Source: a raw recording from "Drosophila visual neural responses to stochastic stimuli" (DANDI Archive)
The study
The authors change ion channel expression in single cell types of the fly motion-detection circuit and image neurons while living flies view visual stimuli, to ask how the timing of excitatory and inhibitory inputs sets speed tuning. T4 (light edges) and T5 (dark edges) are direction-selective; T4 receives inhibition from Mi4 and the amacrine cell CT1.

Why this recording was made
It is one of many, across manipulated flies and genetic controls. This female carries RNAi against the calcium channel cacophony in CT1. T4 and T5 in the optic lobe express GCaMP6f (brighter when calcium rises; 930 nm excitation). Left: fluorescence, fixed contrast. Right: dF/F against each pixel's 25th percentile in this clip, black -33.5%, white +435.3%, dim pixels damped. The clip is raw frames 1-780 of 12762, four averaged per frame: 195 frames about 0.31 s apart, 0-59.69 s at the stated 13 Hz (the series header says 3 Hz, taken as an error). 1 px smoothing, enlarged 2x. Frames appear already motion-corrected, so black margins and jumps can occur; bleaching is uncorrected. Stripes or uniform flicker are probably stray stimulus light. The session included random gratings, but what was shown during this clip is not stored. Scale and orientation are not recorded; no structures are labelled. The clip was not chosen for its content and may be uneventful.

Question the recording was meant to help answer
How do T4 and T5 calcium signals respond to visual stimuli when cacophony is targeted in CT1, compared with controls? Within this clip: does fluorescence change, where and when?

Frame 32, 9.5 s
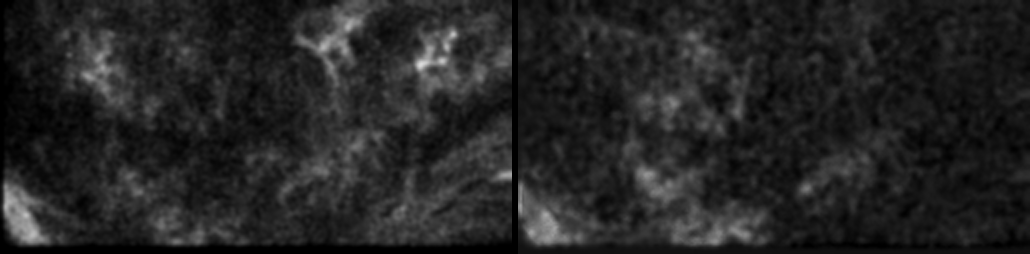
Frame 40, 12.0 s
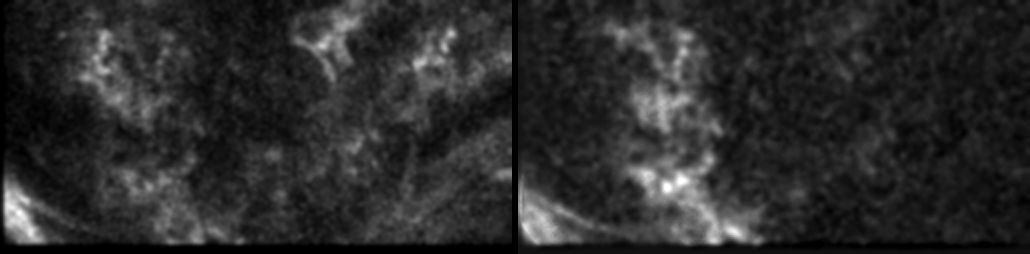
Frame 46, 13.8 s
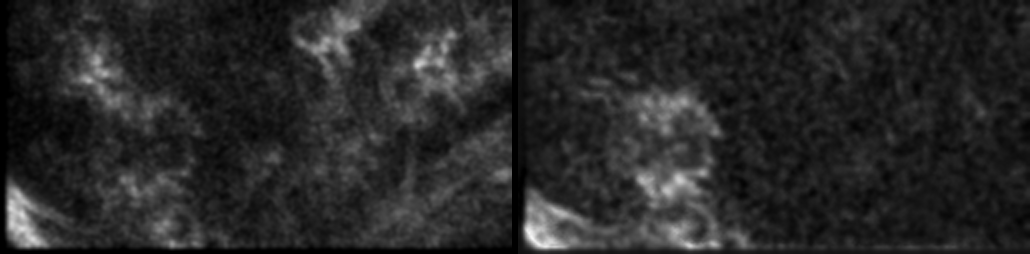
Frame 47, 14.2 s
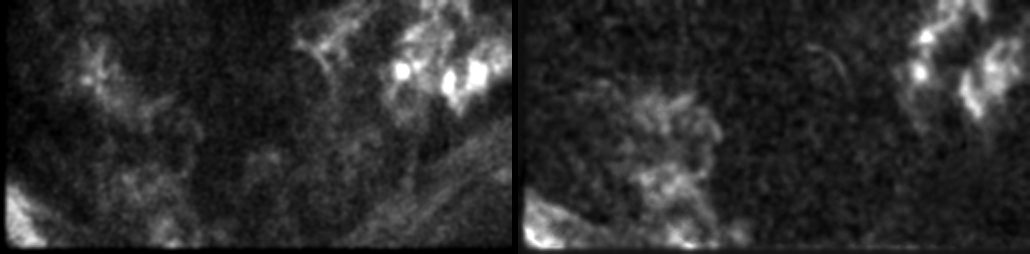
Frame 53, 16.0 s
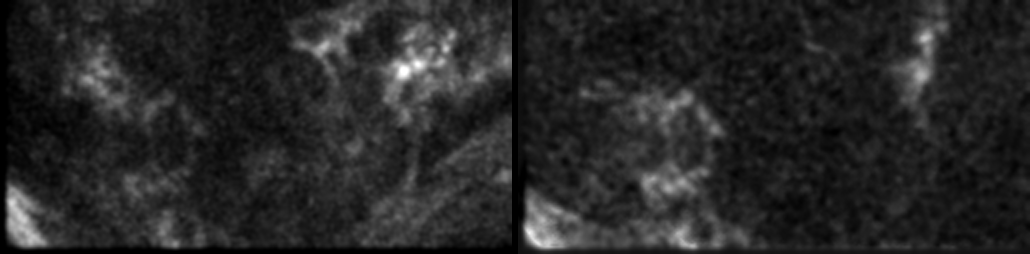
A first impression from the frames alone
The same trio of T4/T5 neurites seems to light at about 79-frame intervals (about 24.3 s). Frames: the close-ups at 9.5, 33.8 and 57.8-58.5 s show signal at nearly the same three places: the thin process ending in a bead, the oblique process and the compact spot. The pattern is moderate at 9.5 s, clear at 33.8 s and weak at 58.5 s. The spacing is 79 frames, then 78-80. The notes report bursts at times shared across flies, but not that the same neurites return on a fixed interval. Knowledge: T4/T5 cells have fixed receptive fields, so a looping stimulus should recruit the same columns at the same phase. Inference: a repeated stimulus segment of about 79 averaged frames best explains this, which would recover missing timing from the calcium alone. Only three passes are seen, one of them faint, and the interval in seconds depends on the assumed 13 Hz.

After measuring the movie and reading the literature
Motion neurons relight because the display repeats itself
The same small fly nerve branches do relight about 24 s apart, but they also light at other times, and in three of five other flies one burst returns most exactly after twice that interval, which points to a scripted visual display rather than to anything new about the cells.

The decisive tests, the full recording and the stimulus log, cannot be run here, so the schedule below is inferred from 60 s of calcium.

T4 and T5 cells each view a small patch of the visual field, so the same branches should light each time a suitable pattern crosses it (established knowledge). The reader saw three neurites light at 9.5, 33.8 and 58.5 s and proposed a segment repeating every 79 averaged frames.

The sighting is real in 3 of 3 passes. The structures lie at the same pixels, the bead rises 10.0, 14.8 and 8.4 noise SDs, and frame 111 matches frames 32 and 191 at r=0.84 and 0.82, while 75 quiet frames stay below 0.42. Among 72 spacings, 79-80 fits the trio best. Shifts are below 2 px and no frames are copies. Averaging four frames could blur timing but not create this.

The interval is not exclusive. The bead also lights at 42 and 154, with no partner 79 frames away. Frames 38-70 show no match at lag 79 in any of six movies.

The timing is shared between flies: activity aligns at zero shift with mean pairwise r=0.344, above the maximum of 0.153 in 3000 random shifts. Mi1-Slo fly 3242 does not pass on its own (0 of 5 pairs), so the claim covers five of six flies, including both controls. That argues against an internal rhythm and against an effect of cacophony in CT1.

In 3 of 5 other flies, including both controls, the bout at frames 29-37 returns best at lag 158 (r=0.46, 0.36, 0.62; lag 79 gives 0.19, 0.11, 0.16). I read this as a longer script in which 79 is a partial match, at about 65%. Evidence against is substantial: it rests on one ten-frame bout seen twice; frames 5-28 do not repeat at 158 in any movie; in this fly the whole-field match is best at 81-82; lag 79 ranks first or second for frames 84-116 in 4 of 6 movies; and a control region peaks at 83 and 162, 79 apart.

Untested are the nature of the epochs, the cellular mechanism, and whether each pass lights the same cell or T4 and T5 neighbours.

The source paper could not be opened and the record stores no stimulus timing. The nearest paper opened, PMC13211874, begins T4/T5 recordings with moving edges and sometimes repeats them. What is left as new is only an approximate schedule for this dataset: ordinary stimulus locking, mildly useful.

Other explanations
(1) A single stimulus segment looping every 79 frames, as the reader wrote. For: trio triple best at 79-80 of 72 lags; lag 79 ranks first or second for frames 84-116 in 4 of 6 movies; control ROI peaks at 83 and 162. Against: bead events at 42 and 154 lack partners; frames 38-70 give r between -0.125 and 0.014 at lag 79 in 6 of 6 movies, best lag 40 in 3 and 60-73 in 3; lag 158 beats 79 for the first bout in 3 of 5 other flies. As an exact loop about 10%; as one recurring epoch within a longer, varied schedule about 70%, compatible with the main explanation.
(2) Internal rhythm of the neurons. Against: zero-shift alignment across separate flies and genotypes. About 1%.
(3) Chance. Against: bead 8-15 SD at the three passes, template test, 72-lag test. About 2%.
(4) Motion, duplicate frames or display. Against: shifts at most 1.9 px; no frame pair more than 20 apart is a copy (smallest squared difference 0.70-0.95 of the neighbouring-frame value over six movies); signal visible in the left fluorescence panel. About 1%.
(5) Different neurites at the same pixels in the three passes (T4 and T5 neighbours, or focus). Not testable here; about 40% for at least one structure.
(6) Cacophony RNAi in CT1 sets the timing. Against: both control flies align in time. About 1%.

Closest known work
Nearest opened: PMC13211874 (passages). Same: T4/T5 two-photon recordings that always begin with ON and OFF edges in four directions, repeated between recordings if the fly moved. Differs: other laboratory, C2/C3 question, no 24 or 49 s return found in the passages. PMC10522332 (passages): T4- or T5-dominant ROIs chosen by light and dark edges, responses averaged over trials. PMC5582866 (passages): T4/T5 receptive fields of a few columns in a retinotopic optic lobe, stimuli repeated three times; explains why the same neurites return. PMC5047565 (passages): topographic T4/T5 terminal maps. PMC9474608: not readable. Left as new: only the approximate timing of this dataset's schedule.

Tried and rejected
Could not be run: autocorrelation over all 12762 raw frames, stimulus code or photodiode comparison (not available here); these are the decisive tests. Raw map correlation at 79: rejected, slow states dominate. ROI autocorrelation at 158 (0.74-0.90): not relied on, only 37 frames overlap. My first reading, that frames 5-37 as a whole repeat at 158: narrowed, since frames 5-28 do not (158 ranks 4 to 128 of 128 over six movies). Sweep direction from activity centroids: inconclusive; same-order diagonals exceed reversed ones for all three trio pairs (0.35 v 0.25, 0.26 v 0.16, 0.28 v 0.25). 3242 has the largest residual shifts, so its negative results are weak evidence. Processing: four-frame averaging blurs timing to about 0.3 s and cannot create matching maps 79 frames apart; the 25th-percentile baseline scales pixels equally at all three passes; the 60 s excerpt is the main limit, allowing one comparison at 158; seconds depend on the assumed 13 Hz.

